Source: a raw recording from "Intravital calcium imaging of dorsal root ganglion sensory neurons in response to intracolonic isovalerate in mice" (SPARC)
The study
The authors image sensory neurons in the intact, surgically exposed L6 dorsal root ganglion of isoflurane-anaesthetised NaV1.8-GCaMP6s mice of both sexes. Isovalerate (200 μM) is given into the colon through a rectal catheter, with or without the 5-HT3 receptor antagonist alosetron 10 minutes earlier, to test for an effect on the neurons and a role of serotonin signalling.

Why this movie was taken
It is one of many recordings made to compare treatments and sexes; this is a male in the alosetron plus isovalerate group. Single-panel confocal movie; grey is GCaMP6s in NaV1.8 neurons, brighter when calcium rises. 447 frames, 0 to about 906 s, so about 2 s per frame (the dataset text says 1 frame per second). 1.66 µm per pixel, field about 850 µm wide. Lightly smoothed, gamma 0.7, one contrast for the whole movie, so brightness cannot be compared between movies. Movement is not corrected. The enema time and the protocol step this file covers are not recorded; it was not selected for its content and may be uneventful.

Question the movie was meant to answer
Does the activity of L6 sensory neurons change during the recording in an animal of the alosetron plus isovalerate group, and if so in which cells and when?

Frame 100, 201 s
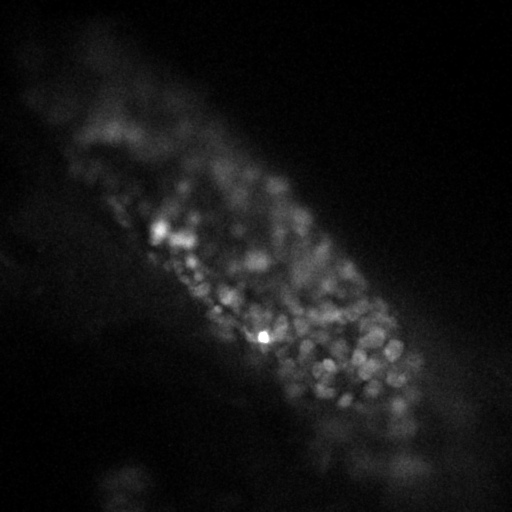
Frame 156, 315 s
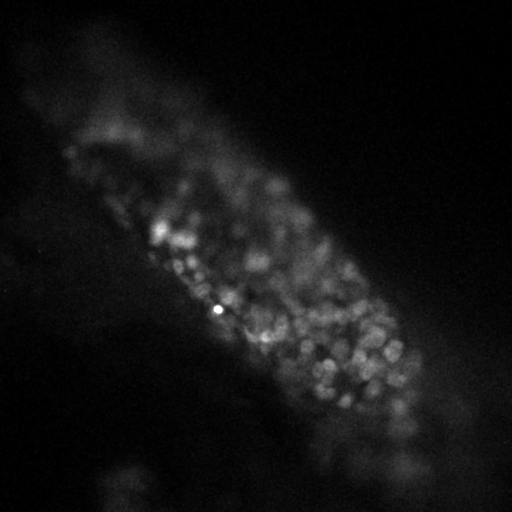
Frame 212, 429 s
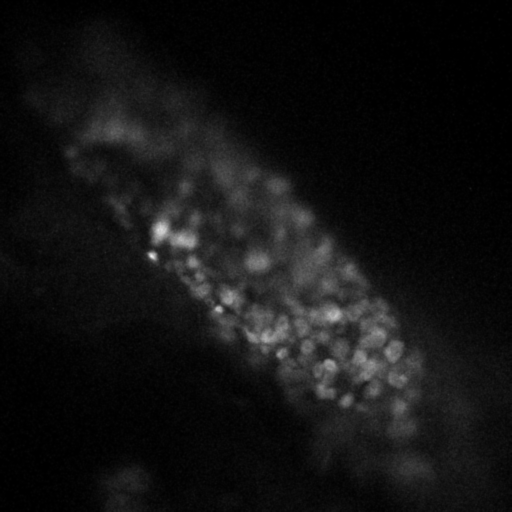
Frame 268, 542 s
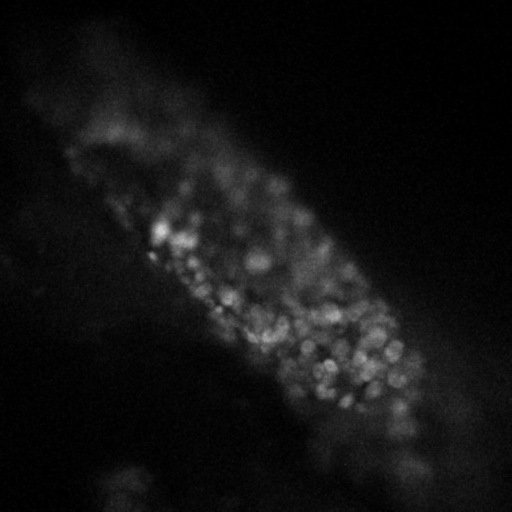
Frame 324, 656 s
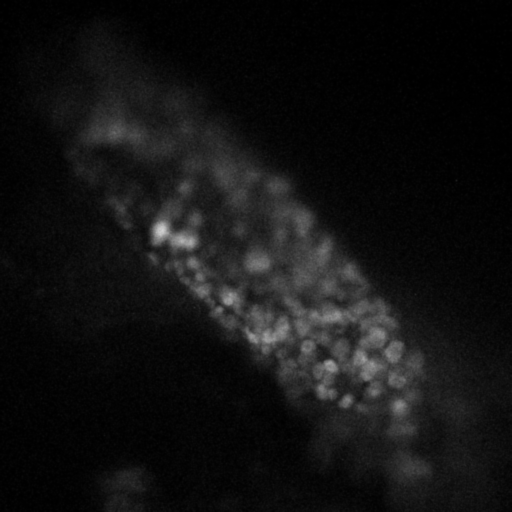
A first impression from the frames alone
The 'steady' packed neuron has two interval lengths: mostly 27-31 s, with recurring short intervals of 20-22 s. Burst times logged in the notes (219, 246, 274, 294, 323, 351, 372, 400, 429, 451, 479, 508, 538, 569, 597, 619, 648 s) give intervals of 27, 28, 20, 29, 28, 21, 28, 29, 22, 28, 29, 30, 31, 28, 22 and 29 s. Twelve fall at 27-31 s, four at 20-22 s and none between. For three rounds every third interval is short. The short intervals end at 294, 372, 451 and 619 s, which are 78, 79 and 168 s apart, so a slow modulation near 80 s is possible. The contact sheets agree with bursts near 429, 569, 620 and 853 s. My inference is that a single jittery pacemaker would not easily give two separated interval classes. Phase resetting by an input, two interacting rhythms, or two overlapping neurons counted as one could do so. The summary's single 28 s period hides this.

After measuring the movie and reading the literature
Rhythmic sensory neuron sometimes bursts early, restarting its rhythm
One sensory neuron in a living mouse burst about every 28 seconds, but 4 of 29 cycles ended roughly 8 seconds early and each time the next burst came a full normal cycle later; two distinct cycle lengths are hinted at but not proved, and what causes the early bursts is unknown.

The claim the data do not support comes first: two separate cycle lengths are not established. Over the 29 clean intervals of this neuron a single mode is not rejected (p 0.17), a left-skewed clock reproduces the gap (p 0.22), and so does a clock with occasional premature bursts (p 0.23). The stretch reported was the one containing all the short intervals; the 13 intervals outside it include none.

What is seen is simpler. One neuron among the packed somata bursts for over 13 minutes, mostly every 26-33 s; calcium jumps within one or two frames and decays over some 20 s. The reader's 17 burst times hold to within about a frame. Four of 29 intervals are only 20-22 s, too short for a symmetric jittered clock to explain comfortably (p 0.05 overall; 0 of 150 surrogates allowing for the choice of window).

The early bursts belong to this cell: each half of the soma gives the same intervals and 4 of 4 footprints match the mean. After all four, the next burst came a normal cycle later, 26.8-30.0 s, where an undisturbed clock predicts 35-37 s. Successive intervals are uncorrelated (r -0.04), which a fixed timetable with jitter would rarely give (p 0.0016). So each burst, early or not, restarts the timing. This rules out two independent superimposed rhythms more firmly than the interval histogram does.

The cause is untested. No trigger appears: a nearby 43 s burster coincides 4 times in 17, as by chance, a field-wide search before the early bursts gives p 0.54, and motion is small. An 80 s cycle predicts ten early bursts, of which only the four used to fit it were early. Early bursts rise less, but from a less decayed level, so that says little.

Could processing have produced it? Drift correction and smoothing act in space and cannot move a burst by 8 s; frames are unique. Sampling every 2 s blurs each onset by up to a frame, enough to sharpen or blur a gap of 2.4 s but not to make a 20 s interval from a 28 s one. Gamma alters rise heights, not times. Choosing the excerpt did sharpen the two-class look.

None of six rhythmic cells in two other movies, or three more here, shows the same short group; the other three movies gave no suitable cell.

Nearest opened work is an injured rat nerve pacemaker with mixed interspike intervals (PMC3858313). New here is only the slow burst scale and the restart, in one cell. Enema time is unknown, so nothing follows about isovalerate or alosetron.

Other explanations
1. Two genuine interval modes or an every-third-cycle pattern, about 0.15. For: window statistics, order p 0.023. Against: one mode not rejected over 29 intervals; 0 of 13 shorts outside the window; order post hoc.
2. One left-skewed or drifting clock, gap due to few events, about 0.15. For: skewed surrogate p 0.22; intervals lengthen with time, rho 0.35, p 0.07. Against: 4 shorts at least 2.8 core SD out.
3. Two overlapping neurons, about 0.03. Against: footprints, half-soma ROIs and restart. Neighbours contaminate the ROI edge near 556 and 715 s, not at early bursts.
4. Slow modulation near 80 s, about 0.02. For: envelope peak at 80 s, which the shorts themselves make; phase clustering p 0.07 after scanning periods. Against: of 10 times predicted by an 81 s cycle only 4 had an early burst, the four used to fit it.
5. A trigger seen elsewhere in the field: not found. The 43 s burster coincides in 4 of 17 (null 3.1, p 0.37); a field-wide search before the early bursts gives p 0.54, with the cell itself at z 2.3 as positive control against a field maximum of 0.9. Brief or unimaged triggers remain possible.
6. Movement: 0.14-0.28 px at early bursts; p95 0.28.

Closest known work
Nearest opened: PMC3858313 (passages): injured rat sciatic nerve pacemaker with period-1, chaotic and period-2 firing, mixing short, middle and long intervals. Same: more than one interval length in one sensory pacemaker. Differs: single spikes, injured nerve, altered calcium. 
PMC3081829 (opened at passages): spontaneous discharge of compressed rat DRG A fibres classed as periodic or non-periodic. Differs: spikes, injury.
PMC11017743 (opened at passages): spontaneous GCaMP6s activity in mouse L4 DRG in vivo; passages read give no interval distributions.
PMC12140901 (opened at passages): vasomotion-triggered clustered firing in injured DRG, none in uninjured; ours is one cell.
PMC10088984 (not opened, abstract): phase resetting in dopamine pacemakers.
Left as new: only that a roughly 28 s calcium burst rhythm in one L6 DRG neuron in vivo restarts after 4 early bursts.

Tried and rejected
Overlapping neighbour; motion; previous burst as predictor; nearby burster and field-wide trigger; 80 s cycle. The gap test of a check missed the main cell (p 1.0), so its cross-movie negatives were dropped and a check used instead. A check's 6-frame 'rhythms' in other2 and other4 are noise.

